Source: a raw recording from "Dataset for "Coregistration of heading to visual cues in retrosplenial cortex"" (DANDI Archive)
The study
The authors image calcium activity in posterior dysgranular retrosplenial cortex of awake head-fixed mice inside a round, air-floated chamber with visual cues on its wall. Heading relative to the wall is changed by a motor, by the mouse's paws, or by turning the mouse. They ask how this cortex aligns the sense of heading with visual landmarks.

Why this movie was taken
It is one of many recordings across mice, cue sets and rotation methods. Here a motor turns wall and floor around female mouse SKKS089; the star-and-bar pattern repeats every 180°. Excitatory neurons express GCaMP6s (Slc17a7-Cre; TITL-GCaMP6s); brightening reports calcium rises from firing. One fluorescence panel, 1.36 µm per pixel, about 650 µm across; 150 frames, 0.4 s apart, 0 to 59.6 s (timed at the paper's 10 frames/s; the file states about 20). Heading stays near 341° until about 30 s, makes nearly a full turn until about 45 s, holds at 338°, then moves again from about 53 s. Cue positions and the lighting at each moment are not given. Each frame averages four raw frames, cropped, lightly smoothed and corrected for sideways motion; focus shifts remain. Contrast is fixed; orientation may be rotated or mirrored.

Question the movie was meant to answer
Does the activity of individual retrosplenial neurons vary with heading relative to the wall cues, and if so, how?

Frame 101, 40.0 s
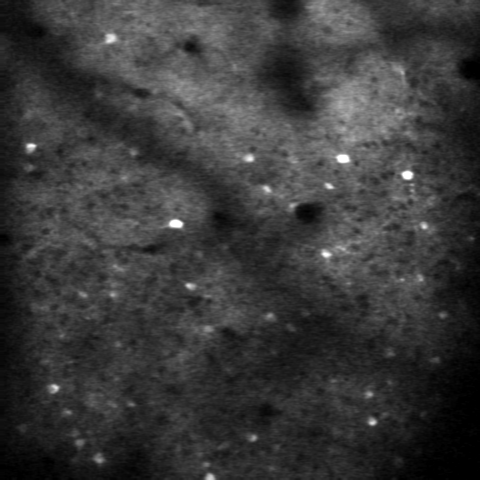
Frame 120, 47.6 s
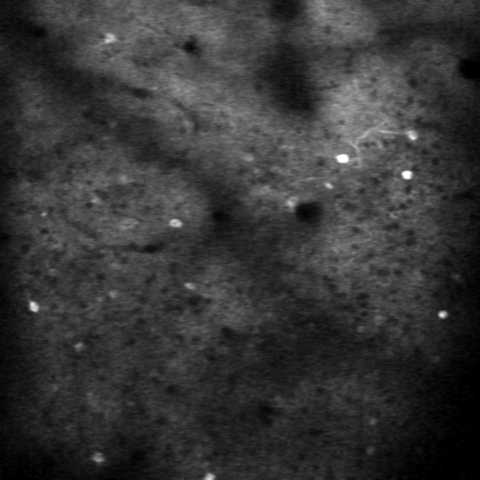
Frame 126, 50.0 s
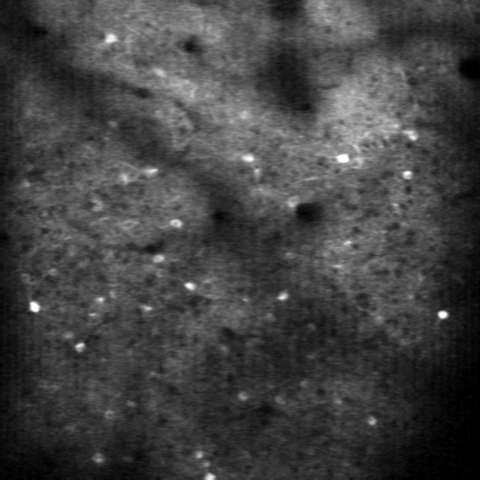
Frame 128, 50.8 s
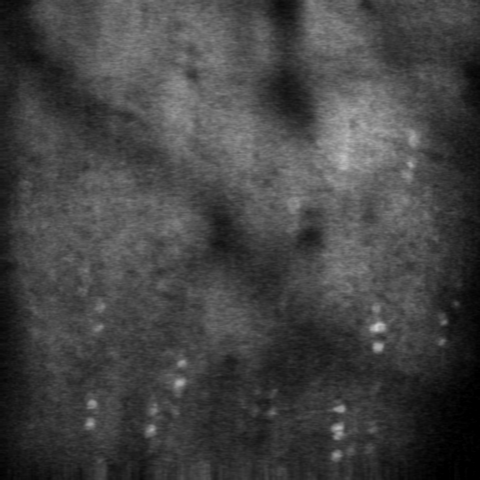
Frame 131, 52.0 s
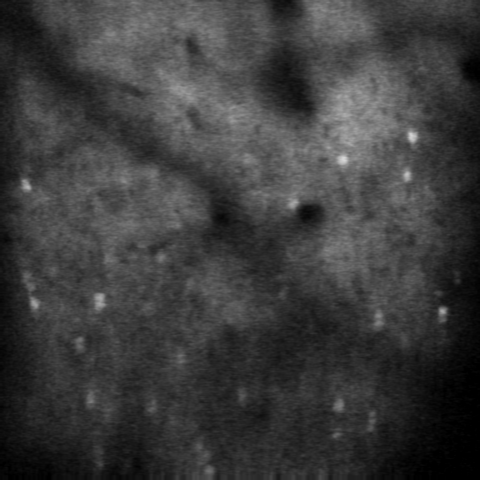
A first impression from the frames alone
One soma, hardly visible with heading still, brightens in both rotations at a similar estimated phase of the 180° pattern. Seen: a soma at the same registered place is bright at about 38.8-44.0 s and again at 54.4-57.6 s. It is not evident in the sheets before about 37 s, nor at 47.6 or 50.0 s, and is faint at 59.6 s. Vessels and dark spots look similar at 52.4 and 55.2 s, yet the soma is only a trace at 52.4 s and bright at 55.2 s, after the wall starts moving, so refocusing alone is a weaker explanation for the second brightening. Inference: at roughly 24°/s the pattern repeats about every 7.5 s, so 38.8 s falls about 1.3 s into the second repeat and 54.4 s about 1.4 s into the new rotation. This would suit a cell following the view, or one driven by wall motion. Against it: no response is seen in the first repeat (about 31-35 s), the plane differs then, the direction and speed of the second rotation are not given, and its onset is hidden by movement before 54.4 s. The notes treat these as separate appearances and do not make this link.

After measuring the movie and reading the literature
Twice-lit neuron does not clearly follow wall pattern
One neuron in mouse retrosplenial cortex lit up once during each of two wall rotations, but stayed dark the first time the wall passed the same headings, so two events from one cell give no support for it following the repeating pattern.

What cannot be tested comes first: there is one cell, two events and one and a quarter turns, with no later laps, depth stack or running record. The cause of either event is untested.

Seen: a neuron below and right of the round vessel brightens twice. The first event starts at about 36 s (111°), peaks near 3,500 units at 38.8-40 s and fades after the wall stops. The second is high at 54.4-57.6 s. Centroids agree within one pixel. It is also faintly visible at 3.6-5.2 s with heading still.

Could the processing have made this? Averaging four raw frames blurs the movement at 50.8-54 s, so the onset of event 2 is unreliable; rigid correction leaves depth shifts. Clipped contrast limits brightness but cannot make a soma appear, and three ring sizes agree. The excerpt is the larger problem: it ends after one and a quarter turns. In matched planes the cell is bright at one time and dark at another (3,491 against 3-384; 3,815 against about 1,100), so activity is real, though the size of event 2 depends on focus.

The link to the 180° pattern is not supported. It assumed constant speed and an onset at 38.8 s. The first event fills 12 of 12 phase bins, so any second event would overlap. At about 351-67° the cell averaged 139 units on the first pass and 2,722 on the second at 352-64°. Frames 146, 148 and 149 match silent frames 81-84 in plane. The peak frames 137-143 do not match any earlier frame well (r 0.48-0.66), so for 352-14° the comparison relies on calcium persisting for seconds. The initial repeat is lit by protocol.

Against my reading of unrelated events: wall speed correlates at 0.60-0.66, and 0.84 with a 6 s lag; the target is the only 1 of 51 late-active ROIs silent on the first pass; only 14 of 150 circular shifts reproduce its pattern; movement proxies do not track it. For it: 7 of 35 still-quiet ROIs are active in both rotations, where 8.5 are expected by independence; 5 of 11 still-quiet ROIs active in rotation 2 skipped the first pass; and in a sibling movie 30 of 458 ROIs were active only in rotation, 55 only in stillness.

I put unrelated events at about 0.5, wall-motion gating and arousal at 0.17 each, pattern locking at 0.05. This concerns one cell and says nothing about landmark cells as a class, which the source paper (PMC10082791) establishes from many laps. Nothing new is established.

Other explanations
1. Locked to the 180° pattern (landmark cell), 0.05. For: such cells are described by the authors. Against: no response at the same phase on the first pass; one broad event in rotation 1 where two were expected; mean phases 20-35° apart. Methods say the initial repeat is lit. Part of the silent pass lacks a depth match at the peak.

2. Unimodal heading cell, 0.03. For: other ROIs here, (81,294), (137,422), (208,328), (292,159), are active at overlapping absolute headings in both rotations, untested statistically. Against: mean heading 198-216° then 354-1°.

3. Driven or gated by wall motion, 0.17. For: speed correlation 0.60-0.66, 0.84 at 6 s lag; decays after the wall stops. Against: about 6 s of turning before the first rise; already 1,090-1,170 at 52.4-52.8 s when heading had hardly changed (heading logged only every 1.5 s here).

4. Locomotion, posture or arousal, 0.17. For: brain movement at 50.8-51.2 and 53.2-54.4 s precedes event 2. Against: no such movement before event 1; proxies r 0.07 to 0.14. Running and pupil not supplied.

5. Mainly focal depth, or two stacked cells, 0.08. For: event 2 peaks in a plane never matched in the first 35 s. Against: centroids within 1 px; bright and dark states in matched planes: 3,491 against 3-384 at r about 0.81, and 3,815 against 1,091-1,170 at r about 0.80.

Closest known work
PMC10082791 (source; opened), the nearest: same preparation and cues; bimodal landmark cells from many laps. Differs: here one cell, two events, with a silent first pass. What is left as new: nothing established.

PMC9761682 (opened, passages): retrosplenial neurons in rats with two- or fourfold tuning in symmetric environments. Same idea of symmetry tuning; differs in freely moving rats and many samples.

PMC8823706 (opened, passages): retrosplenial angular-head-velocity cells, with weaker responses to visual motion in stationary mice. Nearest to the wall-motion rival; differs in electrophysiology and repeated stimuli.

PMC10932540 (opened, passages): thalamic and retrosplenial head direction; the passages found contain nothing on pattern symmetry.

PMC5557927 (abstract only): sparse retrosplenial coding. PMC6055052 (abstract only): model of bidirectional cells.

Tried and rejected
- Match to rec_16005633: best correlation 0.33 with scattered rotations, against 0.95 for a within-movie control; not the same field as far as can be seen.
- Match to rec_16005645: 0.35-0.50 with consistent offset and zero rotation; same cortex likely. Candidate cell about 6 px (8 µm) from the predicted vessel-relative position; plane correlation to an early block falls from 0.88 to 0.65, so not used.
- Tuning correlation between the two passes: median r -0.19 over 139 ROIs, with 22% above 0.5. Few bins and different planes; not used, but it means repeated absolute headings in this field are not a general rule.
- Phase-locking scan in siblings: 2-10% of ROIs below p 0.05, near chance; a weak test with few laps.
- Frame 147 (603 units) matched a different earlier set (frames 84-88, r 0.70-0.72), so it was left out of the matched-plane claim.
- Movement correlation over frames 1-120 was undefined, since the registration found no shift there.
- First registration call failed on a software argument, redone in a check.

